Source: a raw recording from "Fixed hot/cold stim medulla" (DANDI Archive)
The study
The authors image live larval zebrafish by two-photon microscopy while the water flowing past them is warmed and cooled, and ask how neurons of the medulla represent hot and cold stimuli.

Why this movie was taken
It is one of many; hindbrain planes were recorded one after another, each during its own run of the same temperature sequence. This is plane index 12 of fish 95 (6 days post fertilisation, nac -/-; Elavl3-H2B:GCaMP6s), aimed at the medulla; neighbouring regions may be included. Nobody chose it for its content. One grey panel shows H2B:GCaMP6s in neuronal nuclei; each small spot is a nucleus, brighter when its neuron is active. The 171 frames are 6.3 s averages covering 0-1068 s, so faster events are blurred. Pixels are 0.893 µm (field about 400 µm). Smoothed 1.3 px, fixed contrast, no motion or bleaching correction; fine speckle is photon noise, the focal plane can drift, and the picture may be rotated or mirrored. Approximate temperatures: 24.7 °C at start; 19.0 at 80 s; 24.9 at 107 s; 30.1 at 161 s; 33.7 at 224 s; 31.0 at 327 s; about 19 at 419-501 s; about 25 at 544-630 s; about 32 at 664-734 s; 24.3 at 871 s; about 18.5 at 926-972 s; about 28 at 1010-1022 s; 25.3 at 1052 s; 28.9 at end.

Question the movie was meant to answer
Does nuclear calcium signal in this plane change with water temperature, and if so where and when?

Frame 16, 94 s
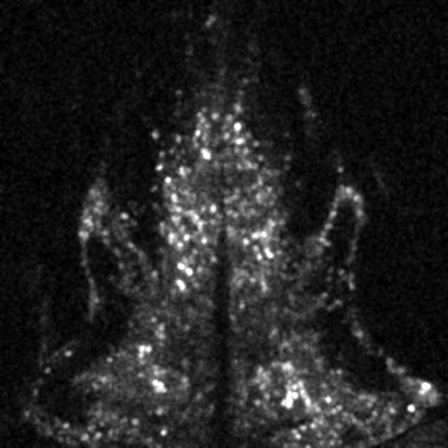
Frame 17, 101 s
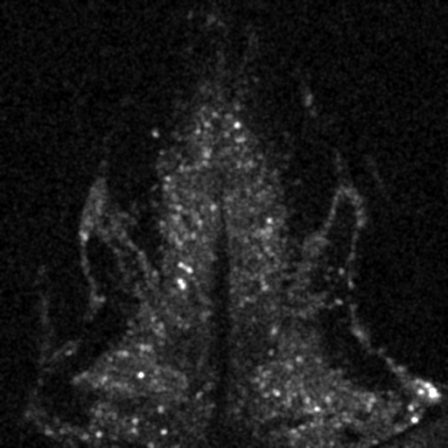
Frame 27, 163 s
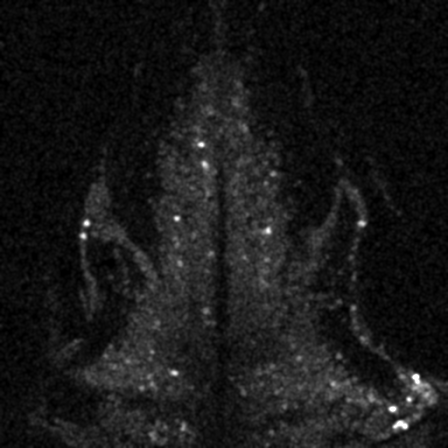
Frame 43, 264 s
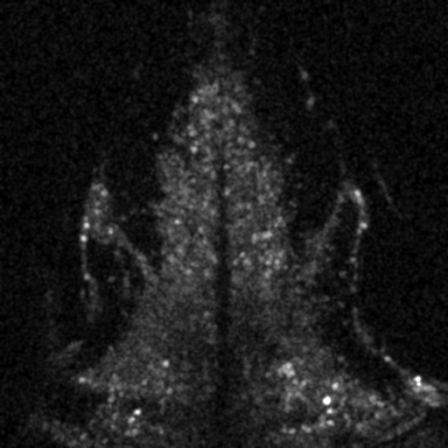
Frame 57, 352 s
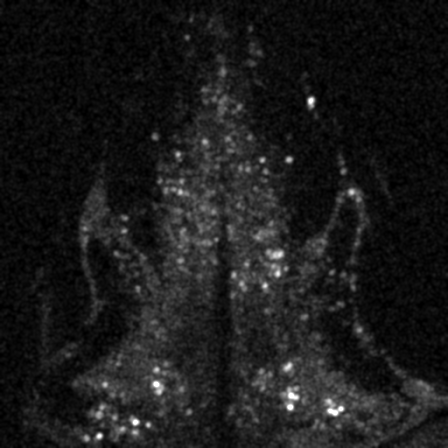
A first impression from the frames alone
A similar set of nuclei appears early in the two fastest rewarmings (94-101 s and 993 s) but not in the slower one. At 94 s and 993 s, both early in rewarming, an enlarged broad-end cluster, a touching pair in the opposite column and a lateral broad-end pair are bright at closely matching places. The notes treated these as separate, unassignable events. At 515 s, in the slower second rewarming, the set is not evident. It could be a post-cold rebound or warming-rate ensemble, or a plane that is crossed only when temperature changes quickly. Cells beside the brain visible at 993 s but not at 94 s show that the planes are not identical.

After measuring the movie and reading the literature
Shared cells belong to brief hindbrain-wide flashes
Many of the same nerve cells are bright at two rewarmings in this young zebrafish, but they also light at other times, and their sudden brightening looks like part of a several-second flash across the rear hindbrain whose link to warming is not established.

What is seen. After registration, 72 of the 150 brightest spots at 94 s coincide with those at 993 s, against about 5% by chance, and the broad-end cluster keeps its shape. The reader was right that these are largely the same nuclei.

They are not reserved for fast rewarming. Of the 72, 57 are as bright at some other time as at the dimmer of the two events. The cluster is bright late in cooling, in the warm phase and during the slow coolings. In the slow rewarming the cluster and column pair are dim, as reported, while a lateral pair lights at 528 s. The column pair is the most selective part.

The plane moves with temperature, and the two frames are each other's best distant anatomical match. Brightness of the set follows anatomical similarity to the first frame (Spearman 0.74), and its dimness in the slow rewarming is about what that predicts. The missing set there is therefore no evidence for sensitivity to warming speed. Both events exceed the trend, but the cells were selected for that, so plane crossing is not excluded.

The other movies suggest what the excess is. Each of the five contains a one-frame flash over the caudal hindbrain on both sides; in all 12 flash frames examined across six movies the caudal rise exceeds the rostral one, often tenfold. Refocusing would not readily do this. In the main movie the contrast is weaker (0.31 against 0.14 at 993 s), and the 94 s frame also carries a large cold response. The flash territory recurs at 609 s, at a steady 25 °C.

Timing is unsettled. Eight of 16 isolated peaks follow rewarming from cold (2.8 expected, p=0.003), but with one movie per fish it is 4 of 10 (p=0.10), and a shift common to all movies gives p=0.07. Flashes accompany five of six third, fastest rewarmings but one of six first and one of six second. That would fit speed, repetition or chance; four of the six movies are one fish. Flashes also occur just after slow rewarming (559 s, 565 s) and in cold (464 s, fish 71).

What is inferred. I think the excess is a swim or struggle event. No tail record or axial reference tests this, and 6.3 s averaging could merge movement with activity. Bout-locked hindbrain activity is known (PMC6134141), as is a calcium surge on cooling (PMC8996001). Only the possible link to rewarming would be new, and it is unproven. The dataset record reports no result.

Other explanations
PLANE CROSSING ALONE (about 20%). For: the plane moves with temperature; with bright cells masked, frames 16 and 159 are each other's best distant match (0.77); brightness of the matched set follows anatomical similarity to frame 16 (Spearman 0.74) and weakly to 159 (0.32); the dimness in the slow rewarming (frames 83-85) is about what that trend predicts (residual -1.4 to 0.1 SD). So absence there is not evidence for a rate effect. Against: frames 159 and 16 lie 4.2-6.1 and 6.3-6.8 SD above the trend, although these nuclei were chosen for being bright there, which inflates it; strong caudal flashes in other planes barely change the rostral brain. 
WARMING-RATE OR REPEAT-DEPENDENT RESPONSE (about 15%). For: isolated flashes accompany 5 of 6 third, fastest rewarmings against 1 of 6 first and 1 of 6 second. Against: speed and order are confounded, 4 of 6 movies are one fish; fish 71, with a flash, was warmed more slowly throughout; plane 7 at 559 s and fish 92 at 565 s flash just after the slow rewarming. 
COLD-RESPONSE TAIL at 94 s: certainly a contributor, caudal columns already about 1.6 at frames 13-15; the set's residual is about 5 SD there too. 
DISPLAY, SPLICE OR NOISE (under 5%): match about tenfold over null; at most 0.35% of pixels saturate. 
AVERAGING/PROJECTION: single plane, no projection. Averaging 15 raw frames (6.3 s) could merge a movement and an activity change into one frame and hides order and duration; it cannot create nuclei at matching places, but a brief movement within the average could add to the flash.

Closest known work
Nearest: PMC6134141 (opened, passages): hindbrain neurons locked to swim bouts in larval zebrafish. Same: bout-locked hindbrain activity, the suspected nature of the flash. Differs: visual stimulus, no temperature change, tail recorded, struggles excluded. 
PMC8996001 (opened, passages): gradual cooling induces a calcium surge in pretectum and hindbrain. Same: resembles the cold response here. Differs: the passages read describe cooling, not a seconds-long flash at rewarming. 
PMC12151342 (opened, passages): thermal stimuli and swim initiation, mixed thermal/motor neurons. Differs: the passages read describe no medullary flash. 
PMC7318612 (not opened, abstract): z-motion artefacts and their correction. 
Left as new: only a possible, unproven timing of the flash near rewarming.

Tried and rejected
Aligning plane 12 to planes 0, 1, 7: correlations at most 0.11-0.14, no cell correspondence claimed. Seeded map search: 64 candidates, no enrichment. Seed-free peaks: at the lowest threshold 14 of 72 with a 25 s lag, null 12.7. After removing cold-peak frames: thresholds 0.05/0.08/0.10/0.15 give 11/39, 9/23, 8/16, 5/8 (independent shifts p=0.046, 0.007, 0.003, 0.007; common shift p=0.10, 0.06, 0.07, 0.08; one movie per fish p=0.53, 0.15, 0.10, 0.15). At 0.10, other warming steps carried a peak in 2, 0 and 2 of 6 movies; no such peak fell in cooling. Window and thresholds were set after seeing the data. Strand and tissue-tip depth gauges also respond to activity and were not used for absolute depth. The statement that depth could not explain the slow-rewarming dimness was withdrawn after a check.

